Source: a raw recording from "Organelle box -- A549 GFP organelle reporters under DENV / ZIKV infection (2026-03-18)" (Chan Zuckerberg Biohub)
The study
Live human A549 lung adenocarcinoma cells, each well carrying one GFP-tagged organelle marker, were imaged in 3D every 6 h on a spinning-disk confocal in two uninfected replicate wells, a dengue-virus well and a Zika-virus well.

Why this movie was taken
It is one of 8 dengue fields (well C2) for the TOMM70 marker, alongside 9 Zika and 16 uninfected fields; it was not chosen for what it shows and may be uneventful. Left, grey: GFP-TOMM70, marking the mitochondrial outer membrane, as a maximum projection that may not span the whole cell depth (gamma 0.7, fixed contrast, brightest parts can saturate). Right, grey: label-free phase of the same field, one plane, reconstructed from brightfield. Scale 0.353 µm per pixel. Only 4 frames, at 0, 6, 12 and 18 h after the first; filming began a few hours after virus was added, dose not given. No channel reports which cells are infected. Cells can move, divide or detach unseen between frames. Bleaching, drift and focus are uncorrected, and fields of one well may overlap.

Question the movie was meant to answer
Do mitochondrial distribution, shape or brightness, or the cells' appearance in phase, change over 18 h in a dengue-exposed well, and does any change differ from uninfected wells?

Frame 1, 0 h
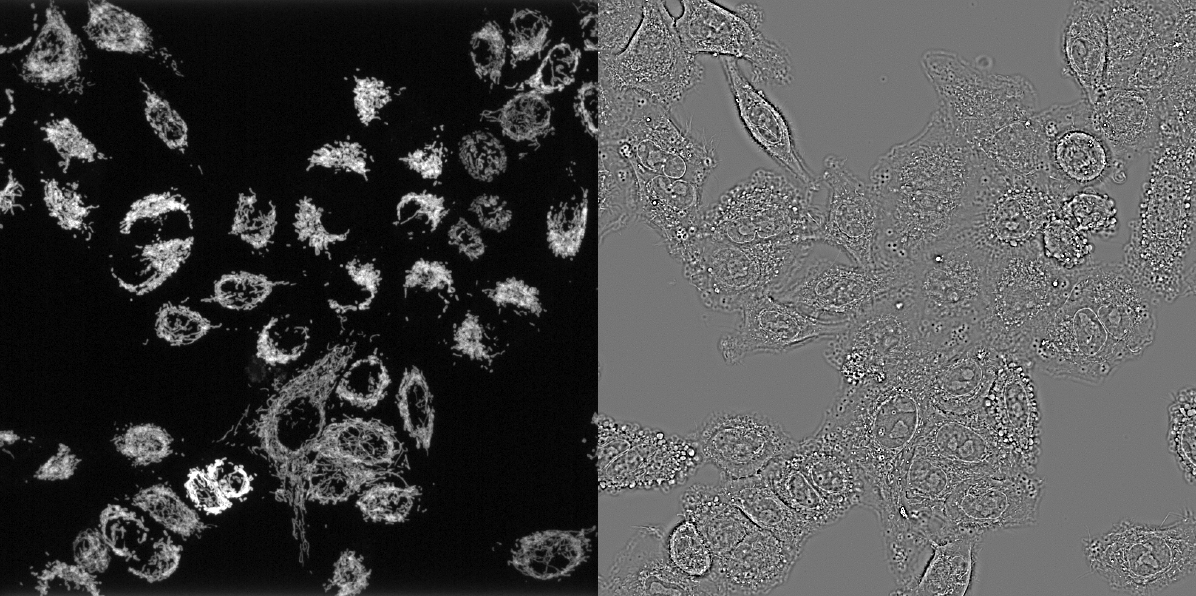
A549 cells are lung epithelial-type tumour cells that grow in spreading islands. TOMM70 sits in the mitochondrial outer membrane, where it receives proteins for import and, in other work, helps relay antiviral signalling from MAVS. Mitochondria are moved along microtubules and constantly fuse and divide. Dengue copies its RNA on remodelled ER and has been reported both to elongate mitochondria, by restraining the fission factor DRP1, and to fragment them, by cleaving mitofusins. The series therefore asks whether network shape or position shifts as infection proceeds.

At this point most cells are spread and attached, with intact mitochondria. Many hold short, dense tubules in a crescent or cap on one side of the nucleus, leaving the thin outer cytoplasm that phase reveals nearly empty. Others ring the nucleus, and one large cell extends long filaments far outward. A rounded cell with dispersed, dim mitochondria is probably in mitosis; the blebbing pair beside it could be newly divided daughters or dying cells. One adjacent pair carries far more TOMM70 signal, probably from higher expression, perhaps as sisters. Granules or vesicles crowd some cells in phase. Such variety, hours after virus addition and without an infection marker, cannot be attributed to dengue; it is the baseline.

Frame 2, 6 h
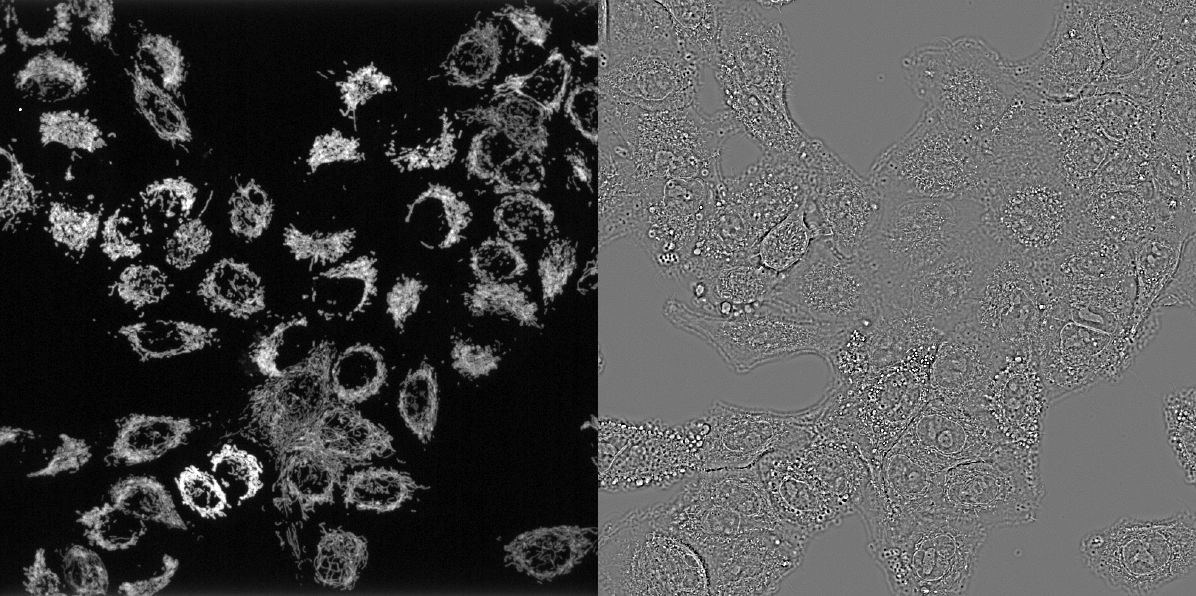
The cells are spreading, moving and dividing, while their mitochondria rearrange cell by cell with no common shift. Neighbouring islands have grown together across bare substrate, and the thick spindle-shaped cell near the upper left has flattened. The rounded cell and blebbing pair are gone; four spread cells with rings or crescents of rather dim mitochondria now occupy that area, the number expected if the rounded cell divided and the pair were two daughters re-spreading. That favours mitosis over death, although nobody saw the divisions. The high-TOMM70 pair has separated and flattened, each with an open ring or crescent, as sisters would.

The large cell keeps long filaments in its tail, but its nucleus is now veiled by a dense mesh. In phase the cell body there has become thick with granules, so piling of cytoplasm or overlap with a neighbour explains the mesh more simply than fission. Near the left side of the island one cell has drawn up into a compact, refractile teardrop packed with tubules, perhaps before or after division. One cell near the upper right carries separated short rods around an empty nuclear zone, while its neighbours keep caps, crescents and rings, probably tracking polarity and spreading. Neither widespread elongation nor fragmentation appears, and TOMM70 brightness shows no clear general change. A few blebs or fragments beside one cell cluster suggest local damage at most. Nothing here is specific to dengue; early infection could leave this network unaltered.

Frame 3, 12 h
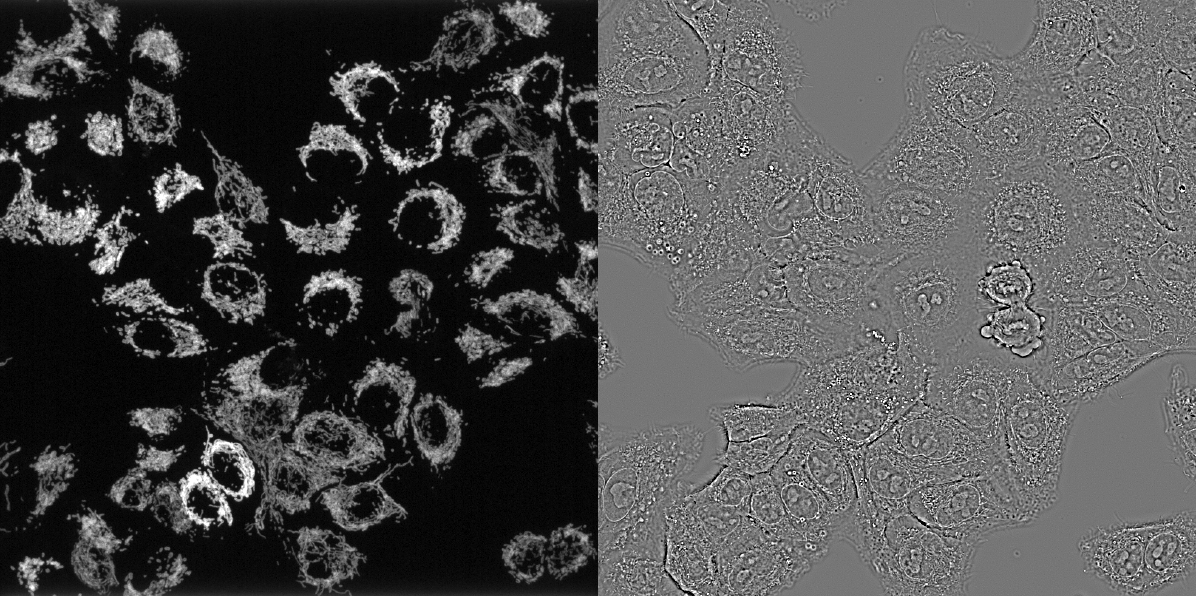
The population is still dividing and moving. The isolated cell at the lower right has become two adjoining cells, each with its own nucleus and mitochondrial network, so it probably divided between frames. A single cell at the lower left edge of the island has likewise been replaced by two smaller cells stacked along a straight border, each with its own compact mitochondrial cap. Right of the island's centre, two equal, rounded, blebbing cells lie pressed together, with dim mitochondria in both. They are probably daughters finishing cytokinesis, although blebbing alone cannot exclude death. This resembles the pair at 0 h and supports that reading.

Spread cells still hold mitochondria in caps, crescents and rings. Two cells instead carry long parallel filaments: a tapered cell left of centre, whose filaments run into a narrow process, and a dim cell near the upper right whose mesh has been drawn out into a curved bundle, probably along microtubules as each elongates. Most neighbours keep short, dense tubules. The high-TOMM70 pair remains bright and adjoining, consistent with a shared, heritable expression level.

The thick, granule-rimmed cells at the left edge and within the island now look flatter and less granular in phase. As the mitochondria at the left edge lie in much the same place, these are probably the same cells having spread, which thins and disperses their granules, though focus or real loss could contribute. Neither general fragmentation nor elongation, nor a population-wide change in TOMM70 brightness, is evident, so nothing yet points to a dengue effect.

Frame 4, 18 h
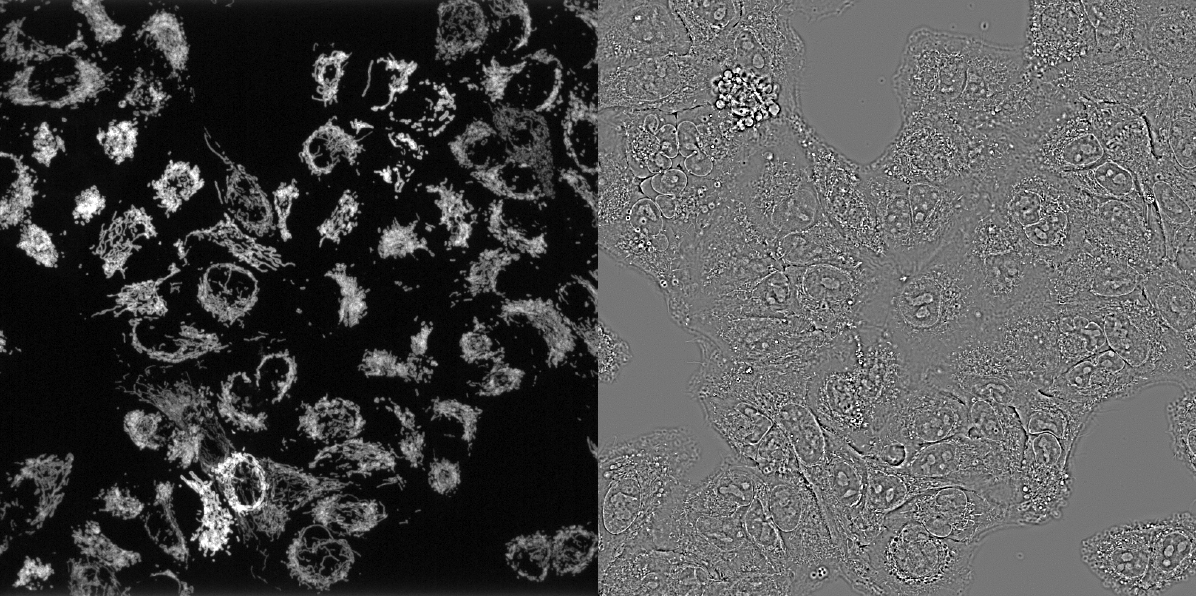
The population keeps dividing and packing together, but one cell has now probably died. Near the upper left, a tight cluster of round, refractile bodies lies where phase showed a spread cell at 12 h. It resembles an apoptotic cell broken into blebs, and the mitochondrial ring there has shrunk to a small patch with a few swollen, rounded bodies. One death is compatible with dengue, ordinary turnover or a failed division. Beside it, several neighbouring cells now have nuclei deeply cut into two or three lobes that face a shared centre, with compact mitochondria pushed to the far side. Two-lobed nuclei stood in this area from the start, so this looks like a deepening of an existing nuclear abnormality rather than a new event. The blebbing pair has gone, leaving flattened cells and no debris, which favours daughters re-spreading. At the island's top, two smaller touching nuclei replace one large nucleus, so that cell has probably divided too.

Mitochondria keep remodelling cell by cell. Several cells left of centre now carry long, roughly parallel tubules, probably drawn out along microtubules as the cells elongate. The dim cell near the upper right has gone the other way: its long bundle has become a fine, granular mesh. Next to it, a few cells hold sparse, separated rods, a pattern one of them already showed at 6 h. One high-TOMM70 cell has stretched into a band while its partner keeps a ring.

These opposite changes, without a general brightness shift, do not amount to a common response.

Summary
A549 cells continually reshape their mitochondria: microtubule transport positions the tubules, while fusion and fission set their length. TOMM70 marks the outer membrane. Known work links it to antiviral signalling (PMC7583919). Dengue has been reported to elongate mitochondria and, in A549 cells, to impair fusion by cleaving mitofusins (PMC4696832).

At 0 h most cells carried caps, crescents or rings of short tubules beside the nucleus, and one large cell had long filaments. By 6 h islands had merged, a rounded cell and a blebbing pair had given way to four spread cells, and granular cytoplasm and a dense mesh veiled the large cell's nucleus while its long tail filaments remained. At 12 h two single cells had become pairs and another blebbing pair had appeared, all probably from division; that pair had gone by 18 h, leaving flattened cells. At 18 h a cluster of refractile bodies probably marked one death, beside cells with deeply lobed nuclei. Some cells then had long parallel tubules, one had lost its long bundle for a granular mesh, and a few held sparse rods. The cells grew from covering about three quarters of the field to nearly nine tenths, while mitochondria changed cell by cell.

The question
No dengue-specific change is evident. Mitochondrial shape and position change in individual cells in every interval, but no common shift to elongation, fragmentation or perinuclear collapse appears. Mean TOMM70 brightness over mitochondria falls about 8% in 18 h; three uninfected fields from two wells range from a 1% rise to an 11% fall, so bleaching or normal drift suffices. Those fields also crowd, contain caps, rings, long filaments, rounded dividing cells and lobed nuclei, and one holds a persistent blebbed, refractile cell body. Two other dengue fields look similar, with dead-looking cells in each. These counts are too small to compare death rates. A simple object-size measure did not single out even the visibly sparse cells, because crowded tubules merge in projection, so a modest shift in length remains possible. So does an effect in a minority of infected cells, since no marker identifies them, or one arising later. Virus was added before filming, so 0 h is not an uninfected baseline.

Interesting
First, two adjoining cells stay brighter in TOMM70 than their neighbours from 0 to 18 h, by at least 1.4 times since the brightest parts saturate, while their networks diverge. They are probably sisters sharing a stable expression level. An uninfected field holds a still brighter group, so this is a property of the line, not of infection. I am confident of the brightness, less of kinship; lineage tracking would test it.

Second, cells crowded with round granules at 0 and 6 h, notably at the left edge, look smoother at 12 and 18 h. Dengue can drive cells to consume lipid droplets (PMC3185800), but the same smoothing occurs as granular cells flatten in an uninfected field, so spreading is the simpler reading. A lipid-droplet dye with infection staining would decide.

Third, near the upper right, one cell carries separated short rods from 6 h and a few cells hold sparse ones by 18 h, while a dim neighbour changes from mesh to long bundle to granular mesh and cells left of centre gain long tubules. This could reflect stress-driven fission in some cells and stretching in others. Confidence in the shapes is moderate, in cause low. Minute-scale 3D imaging with a membrane-potential dye and viral NS3 staining would help.

